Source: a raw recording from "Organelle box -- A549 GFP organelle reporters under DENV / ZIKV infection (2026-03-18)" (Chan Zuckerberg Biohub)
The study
Live human A549 lung adenocarcinoma cells, each well carrying one GFP-tagged organelle marker, are imaged in 3D every 6 hours on a spinning-disk confocal, in two uninfected wells, one dengue-virus and one Zika-virus well. The collection allows organelles and cell form to be compared across these conditions.

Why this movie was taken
It is one of 8 dengue fields (well C2) with this marker; nobody chose it for what it shows, and it may be uneventful. Left panel: GFP-tagged TOMM70, marking the mitochondrial outer membrane, as a maximum projection that may not span the full cell depth (gamma 0.7, fixed contrast, brightest parts may saturate). Right panel: label-free phase of the same field, one plane, reconstructed from brightfield. 0.353 µm per pixel. Only 4 frames, at 0, 6, 12 and 18 h after the first; filming began a few hours after virus was added, exact delay and dose not given. No channel reports which cells are infected. Cells can move, divide or detach unseen between frames. No correction for bleaching, drift or focus was added. Fields of one well may overlap and are not independent replicates.

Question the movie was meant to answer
Do the mitochondrial network, cell shape or cell number change over 18 h in a dengue-virus-treated well, and if so, how and when?

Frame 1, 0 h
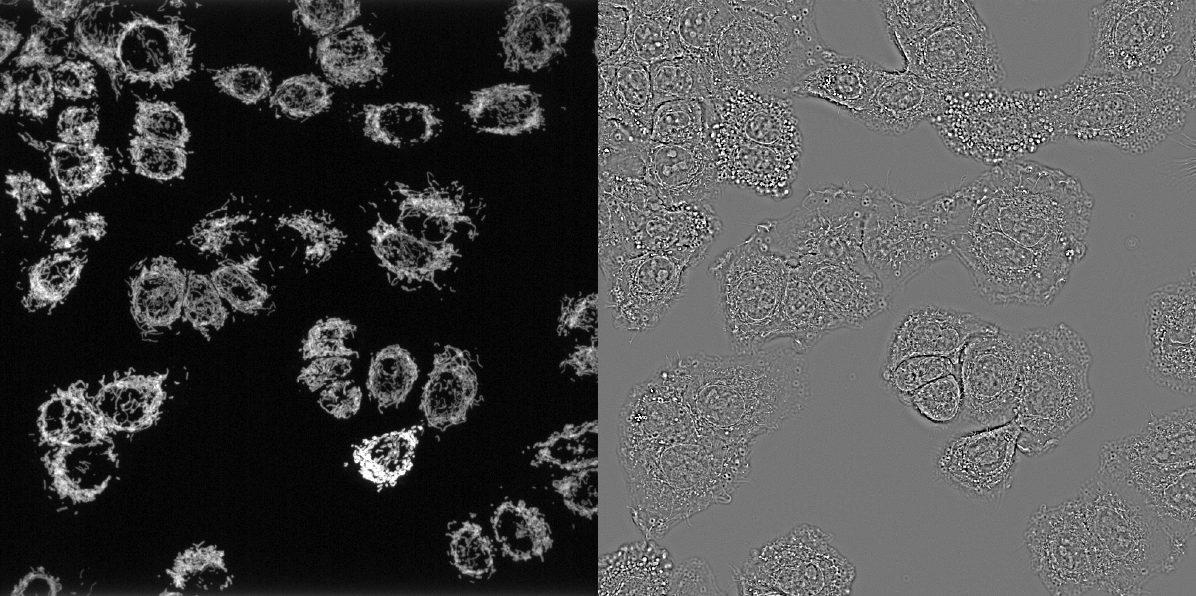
These A549 cells, a lung adenocarcinoma line with alveolar type II-like features, are mostly attached and spread in small epithelial islands, with mitochondria forming threadlike networks. TOMM70 is an outer-membrane receptor that accepts chaperone-bound precursor proteins for import, so its GFP tag outlines each mitochondrion but does not report membrane potential or respiration. Fusion, fission and transport along microtubules normally set the network's shape and position. Dengue replicates on ER membranes, which contact mitochondria; other studies report both elongation, linked to reduced DRP1 activity, and fragmentation, linked to mitofusin cleavage. Either could affect energy supply and MAVS antiviral signalling, so the direction here is open.

At this point most cells keep their mitochondria crowded around the nucleus, with distinct filaments and some short pieces reaching into the cytoplasm, while the thin lamellae seen in phase hold few. One compact, tapering cell below the central group has far brighter, clumped TOMM70 signal, probably from higher reporter expression, greater thickness or stress. A few cells are packed with refractile granules, possibly lipid droplets, lamellar bodies or vacuoles. Since infection is unmarked and filming began after virus addition, neither feature can be attributed to dengue, and this is not a true pre-infection baseline.

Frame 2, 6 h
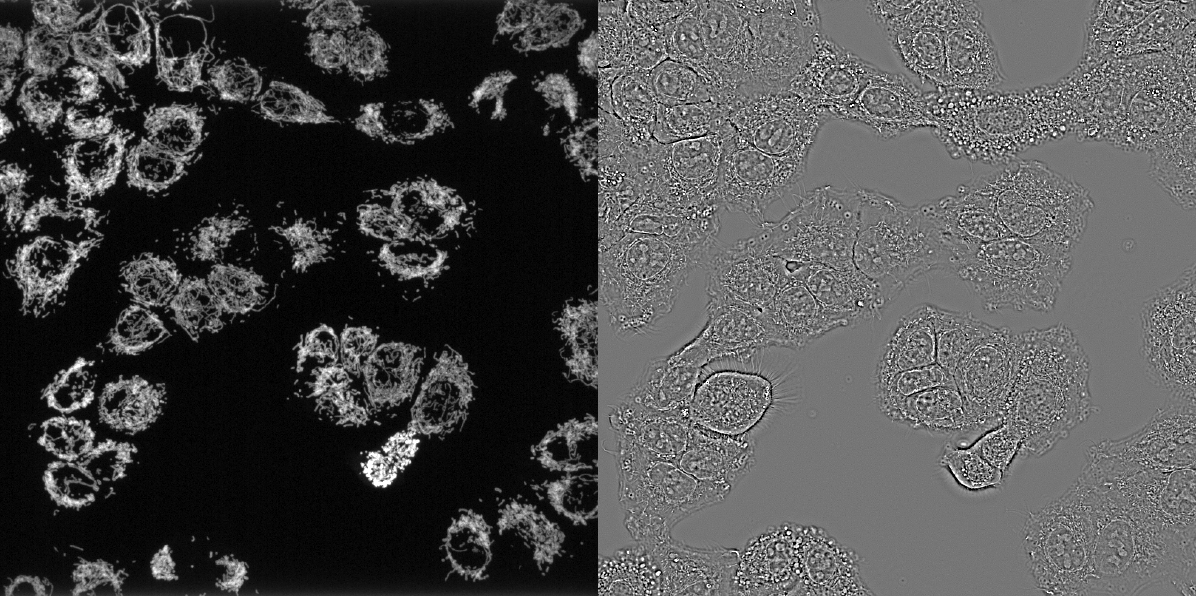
Most cells keep fusion and fission in rough balance: their mitochondria remain threadlike around the nucleus, and mean segment length stays near 2.3 µm across the field. The main change is division. The bottom cell and the cell at the right end of the upper bridge each give way to two nuclei, probably new daughters, whose mitochondria sit as caps on their outer sides. In other human cells Miro and CENP-F carry mitochondria away from the division plane at cytokinesis [PMC4538849], which could leave this arrangement. The lower-left island also gains nuclei, and a fourth cell joins the central-left row, by division or migration. Next to it, one cell has become thick and compact, with retraction fibres and a dense tangle of short mitochondria; it may be rounding for mitosis or losing adhesion.

The bright cell has probably divided too: a boundary now separates two compact lobes, each with its own cluster of mitochondria. These were already short, thick rods and rings and are now rounder still, which fits mitotic fission, stress or TOMM70 overexpression.

Near the upper edge, by contrast, a few mitochondria form unusually long loops. The granule-packed pair at upper left has lost most of its granules while the new bottom pair has gained them, so this state appears reversible. None of these changes identifies dengue infection.

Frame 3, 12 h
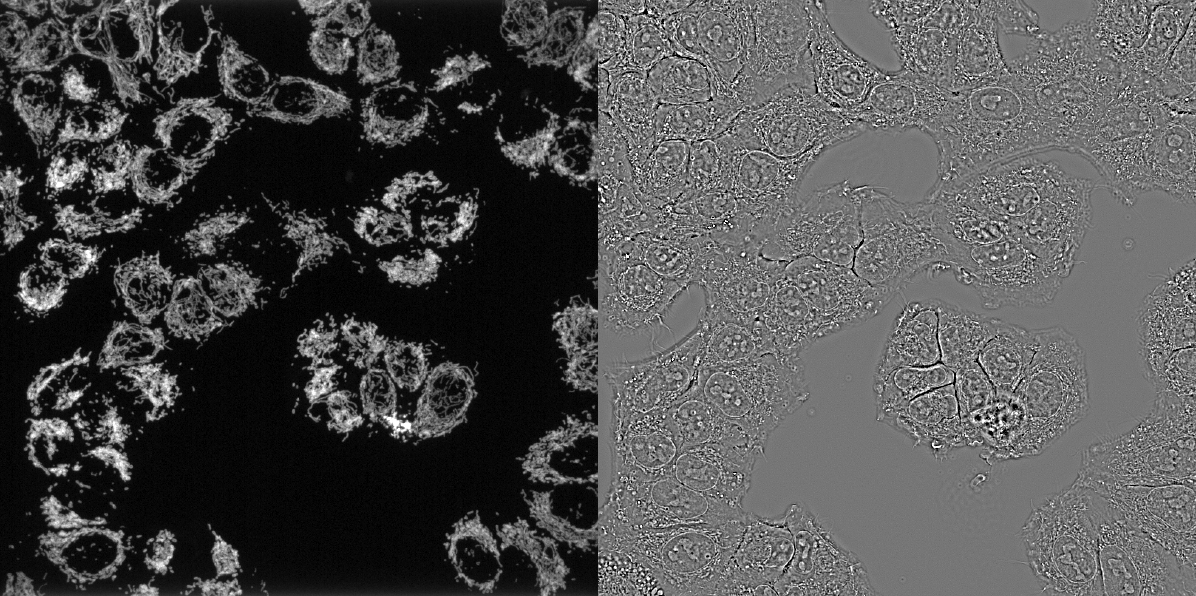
The bright, probably divided cell has died. Where its two lobes lay there is bare substrate, and a cluster of dense, bleb-like fragments now sits against the central island, with only a small, intense TOMM70 remnant. Neither lobe is recognisable as a living cell, so both may have been lost. Apoptosis fits, and neighbours may be clearing the remains, but nothing here shows the cause or any engulfment.

The surviving cells keep dividing and closing gaps. Beside the fragments, two smaller cells occupy the place of one larger cell, and the upper-central group goes from three nuclei to four. The thick cell in the lower-left island is gone, flat cells fill its site and the island holds one more nucleus, so it more likely divided or re-spread than detached. The bridging cell above and the bottom pair have lost most of their granules, again suggesting turnover.

Mitochondria are now more often gathered on one side of the nucleus: roughly a third of cells, against about one in eight at 0 h. The shift is clearest in the lower-left and upper-central groups and the left of the central island, where many pieces are also short, while the central-left row stays filamentous. Recent division, altered microtubule transport or increased fission could do this. Uninfected fields hold similar one-sided caps, so the pattern does not by itself point to dengue.

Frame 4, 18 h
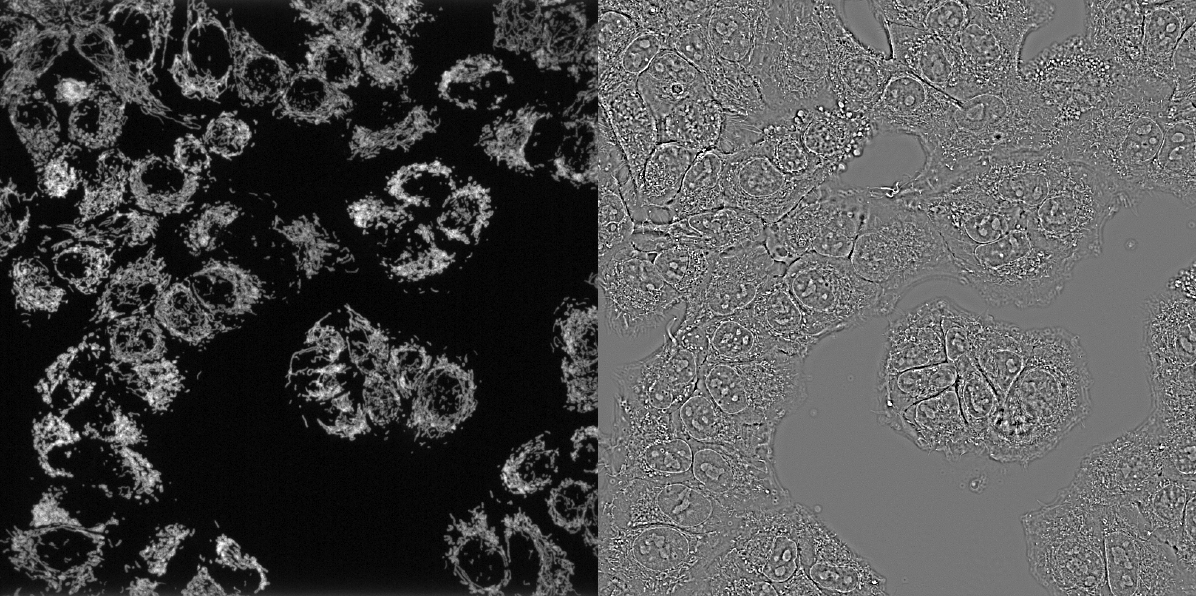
The epithelium keeps proliferating and closing its gaps, with no field-wide mitochondrial collapse. Near the upper left, two small, compact cells stand beside the ring-shaped cell where one larger cell was, probably new daughters. Phase shows rounded bodies around the outer one, either blebs or the granules seen in other cells; its mitochondria remain threadlike, so a post-mitotic state seems likelier than apoptosis, though early death cannot be excluded. A cell at upper right has also become packed with granules, as others have cleared theirs.

The bright TOMM70 remnant has all but disappeared, and the dead fragments have shrunk to a small granular cluster overlying a spread neighbour. This fits uptake and lysosomal breakdown by that neighbour, but simple dispersal is possible.

Mitochondrial changes still run in opposite directions. Left-hand cells of the central island now extend long filaments where pieces were clumped, so that state was at least partly reversible, while a lower-left cell's threads have become rounder and beaded, suggesting local fission or swelling. One-sided mitochondria persist in about a third of cells. Over 18 h the field goes from roughly 45 to 65 nuclei with one clear site of death. Uninfected fields also grow and hold one-sided and granule-packed cells, so nothing here can be attributed to dengue without infection labelling.

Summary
A549 mitochondria are reshaped by fusion, fission and microtubule transport, and TOMM70-GFP outlines them through their outer membrane. At 0 h most cells hold threadlike networks around the nucleus, in separate epithelial islands. By 6 h several cells have probably divided, some leaving mitochondria as caps on the outer sides of the daughter pair. The unusually bright cell, whose mitochondria were short and thick from the start, also becomes two compact lobes and probably divided. By 12 h both lobes are gone and a cluster of bleb-like fragments lies against the island, which fits apoptosis. By 18 h only a small granular cluster remains over a neighbour, perhaps being cleared.

The surviving population grows more crowded, from roughly 45 to 65 nuclei, and the cell-covered area rises from about 66% to 81%. The lower-left island joins the cells above it by 6 h and those below by 12 h. One-sided mitochondria are present in a few cells at 0 h and in about a third of cells at 12 and 18 h, chiefly in the lower-left and upper-central groups. The central-left row stays filamentous, and some central-island cells regain long threads. Granule-packed cells appear and clear within single intervals.

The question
Partly. Cell number rises across 0 to 18 h, islands merge by 12 h, and only one site of death is clear (6 to 12 h, with clearance by 18 h), so this field shows no widespread cell killing. Most cells stay flat and spread. Mitochondria change in position more than in length: one-sided perinuclear caps become commoner (about 12% of cells at 0 h, 31% at 12 h), while mean segment length stays near 2.3 µm and individual cells shorten or elongate. None of this is clearly due to dengue. Three uninfected fields also grow and keep segments near 2.3 to 2.5 µm; one-sided cells reached 44% in an uninfected field scored at 12 h, and granule-packed cells occur there too. These are few fields, scored by hand and not matched for density, so a modest effect could be missed. Dengue can cleave mitofusins and impair mitochondrial fusion in A549 cells [PMC4696832], but infection is unmarked here and its dose and exact timing are unknown. Six-hour gaps hide most divisions, and projection can make thicker cells look clumped.

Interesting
1. Mitochondria gather on one side of the nucleus, already in two probable daughter pairs at 6 h and more widely at 12 and 18 h. Outward transport at cytokinesis, known from other human cells [PMC4538849], could start this; crowding or dengue replication membranes could add to it. The redistribution is fairly clear, its cause is uncertain, and its presence in uninfected cells argues against a dengue-specific sign. Score mitochondrial asymmetry against time since division and NS3 or double-stranded RNA staining.

2. Refractile granules fill whole cells and then largely clear: the upper-left pair by 6 h, the bridging cell and bottom pair by 12 h. The bottom pair and the compact upper-left pair at 18 h are probably new daughters, so some of these bodies may be post-mitotic blebs, but single cells carry them too. Lipid droplets, lamellar bodies or vacuoles remain possible. I am confident the state reverses and is not specific to the dengue well, but not what the granules are. BODIPY or a membrane dye with imaging every few minutes would distinguish these.

3. The brightest TOMM70 cell is the one that dies, apparently after dividing (0 to 12 h). High reporter load might sensitise cells, a faulty division might kill the daughters, or stress and thickness might raise the signal. One cell cannot decide. Track survival against starting brightness and division in uninfected wells, with a caspase reporter.

